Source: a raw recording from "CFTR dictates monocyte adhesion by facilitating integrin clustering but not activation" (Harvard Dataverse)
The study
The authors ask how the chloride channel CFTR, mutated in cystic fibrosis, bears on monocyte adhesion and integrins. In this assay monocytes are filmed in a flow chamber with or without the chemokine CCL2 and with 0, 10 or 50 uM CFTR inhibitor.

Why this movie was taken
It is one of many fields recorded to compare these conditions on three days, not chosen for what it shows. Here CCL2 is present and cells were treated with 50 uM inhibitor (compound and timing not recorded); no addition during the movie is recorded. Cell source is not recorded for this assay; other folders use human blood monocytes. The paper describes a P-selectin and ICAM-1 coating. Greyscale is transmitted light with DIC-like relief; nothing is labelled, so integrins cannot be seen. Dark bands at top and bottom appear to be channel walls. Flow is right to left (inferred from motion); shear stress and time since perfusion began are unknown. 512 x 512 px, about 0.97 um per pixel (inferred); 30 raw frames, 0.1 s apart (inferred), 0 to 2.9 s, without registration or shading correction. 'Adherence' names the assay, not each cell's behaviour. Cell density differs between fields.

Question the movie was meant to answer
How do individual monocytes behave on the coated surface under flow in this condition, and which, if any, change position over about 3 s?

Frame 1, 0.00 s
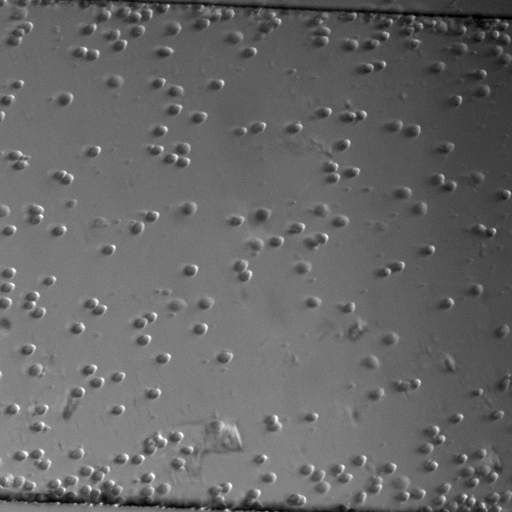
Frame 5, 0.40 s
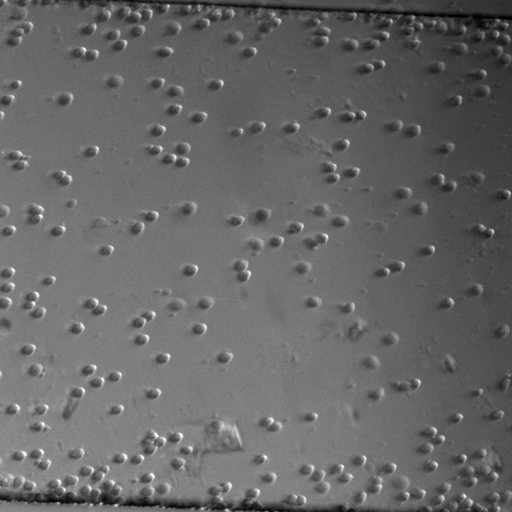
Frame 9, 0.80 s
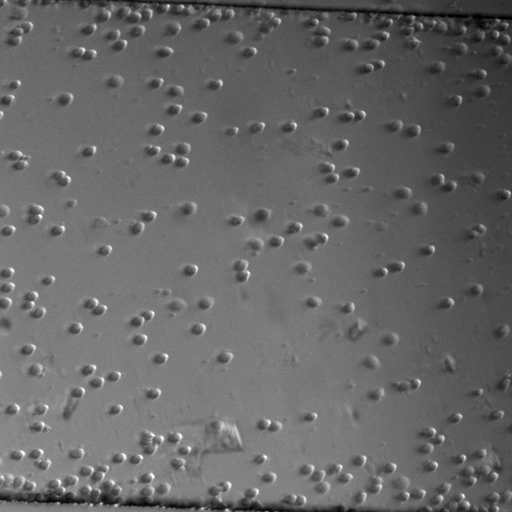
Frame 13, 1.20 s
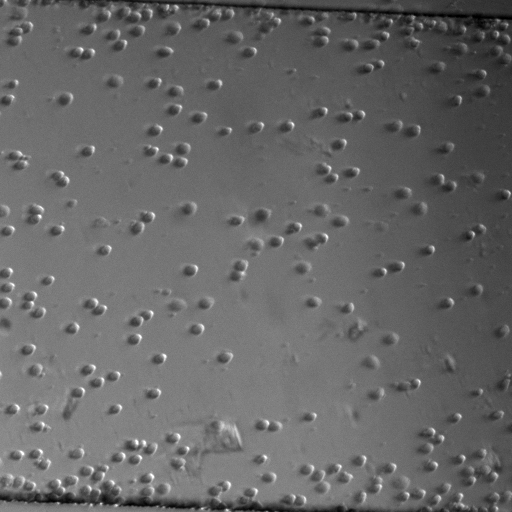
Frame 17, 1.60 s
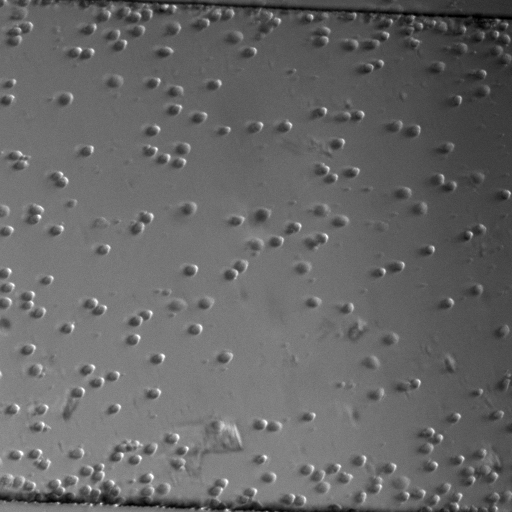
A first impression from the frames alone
Monocyte with a beaded aggregate transfers from one adherent cell to the next. Seen: the unit leans over a first nearly fixed cell, swings past it at 0.8-1.0 s, stretches into a chain that touches a second fixed cell by 1.5-1.6 s as its tail clears the first, then pivots on the second. It travels roughly 55 µm in all and neither anchor is torn off. Inference: adherent cells can act as successive footholds for a unit whose own floor bonds are weak. The beads may be platelets, blebs or fragments; platelet P-selectin could bind PSGL-1 on both cells and serve as the adhesive link. Bonds to the coating could also be the real brake.

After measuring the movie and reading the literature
Beaded monocyte clump somersaults past two neighbouring cells
One monocyte carrying a clump of small beads flipped end over end downstream, pausing beside a stuck cell and then a slowly rolling one, but a pair of cells elsewhere did a similar flip on bare floor, so the neighbours need not be doing the holding.

In the lower left of this movie one monocyte, joined to a clump of small beads, travels about 55 um downstream in 2.9 s. The path is real: the field shifts by no more than 0.35 px, and only the moving end goes out of focus. What cannot be tested here is which bonds hold it, or what the beads are.

The unit somersaults. In frames 1-9 the beads lie downstream of the cell, beside a first adherent cell. In frames 9-11 the cell end swings over and lands downstream, beads trailing. In frames 11-16 the unit stretches, the cell advancing about 11 px while the rear bead advances about 6. The cell meets a second neighbour at frame 16, and a gap from the first is visible at frame 17. In frames 18-22 the beads swing over the cell. At frame 30 the cell end blurs, perhaps lifting again.

The first neighbour does not move. The second is not fixed, as the reader thought, but rolls 8.4 px. It moves faster while touched, yet 21% of 48 comparable rollers vary as much, so no load on it is shown.

Are the neighbours footholds? For it stand the order of contacts, the stretching, a similar handover along a row of cells in one other field, and at least 10 of 52 reviewed events in which a cell swings round a touching neighbour. Against it stands one pair of cells that flips and stops on bare floor, its nearest other cell 32-35 px away. That is a single case, but it is the result the first reader named as refuting. Single cells also step and stop alone, and the unit's last lift begins as it leaves the second neighbour. A count of neighbours near jumps gave mixed results across movies. Floor bonds can therefore do this; I put them at about 60% as the main brake, neighbours at about 30%.

Swings round neighbours occur in all five other movies, including one with neither CCL2 nor inhibitor, so nothing ties them to CFTR; rates were not compared. A single-plane view can make overlap look like contact, which limits the claim of touching but not the path.

The source paper could not be opened. The nearest known work opened is a review describing platelet-monocyte aggregates that support secondary recruitment of monocytes; another paper shows rear tethers breaking and swinging forward, some with grape-like structures. What remains new is small: one beaded unit meeting two neighbours in turn. Platelet and membrane labels, and a non-adhesive floor, would decide.

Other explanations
1. Footholds: the unit bonds to anchor 1, then anchor 2. For: contact order, stretch in f11-16, handover-like event in other7 f1-20, frequent swings round neighbours. Against: 1 bare-floor pair flip; no load measurable on either anchor. About 30%, in a form where neighbours are a main brake.
2. Steric or hydrodynamic obstruction as main brake: it pauses alongside and goes round. Against: in f11-15 it moves slowly although already downstream of anchor 1 and not yet touching anchor 2. About 10%.
3. Platelet P-selectin as the link: beads look grape-like but could be platelets, blebs, debris or pulled membrane. Untested.
4. CFTR inhibitor or CCL2 effect: not supported; swings round neighbours also occur with neither (other5). Rates were not compared.
5. Imaging artefact: drift is excluded. The movie is a single-plane transmitted-light view, so overlap in projection can look like contact; this affects the claim of touching, not the path. Frames are raw, not averaged; 3 s and 0.1 s steps hide the swing itself and what followed.

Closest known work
PMC4673595 (opened in passages), review: says secondary recruitment of monocytes is supported by adherent platelet-monocyte aggregates with platelet P-selectin as a bridge, citing da Costa Martins et al. 2004 (original not opened). Same: monocyte aggregates and adherent cells linked under flow. Differs: capture from flow onto endothelium, platelets identified.
PMC4928115 (opened in passages): neutrophils on P-selectin; load-bearing tethers break, cells microjump and pivot, tethers swing to the front within 100 ms, grape-like structures occur on tethers. Same: rear part swings forward. Differs: single cells, no neighbour.
PMC3281875 (opened in passages): tumour cells form transient aggregates with adherent neutrophils, captured on the downstream side. Differs: tumour cells, one anchor.
PMC8230032 and PMC10407253: not opened; tether biomechanics; adherent neutrophils aiding later transmigration.
Left as new: one beaded unit meeting two neighbours in succession, n = 1.

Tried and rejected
Load on anchor 2 from its speed: not shown, 21% of 48 rollers match or exceed it. Displacement of anchor 1: none beyond overlap. Enrichment of jumps near neighbours: after a jump, neighbour within 14 px in main 2/8, other2 0/3, other3 3/5, other5 2/5, other7 10/11, other8 4/4, against persistent cells 66/197, 99/231, 41/152, 26/107, 68/226, 289/509. These include duplicate links and cannot separate neighbours from partners in the same unit; other7 and other8 go against a floor-only reading, main and other2 against footholds; no overall claim. The detector did find the reported f9-11 jump. Review of 52 events: selected by size and away from edges, classified by eye from five frames each, so only minimum counts are given. Template tracking of the cell in f1-9 drifted onto the beads and was dropped. Events at the upper wall were too crowded to read.

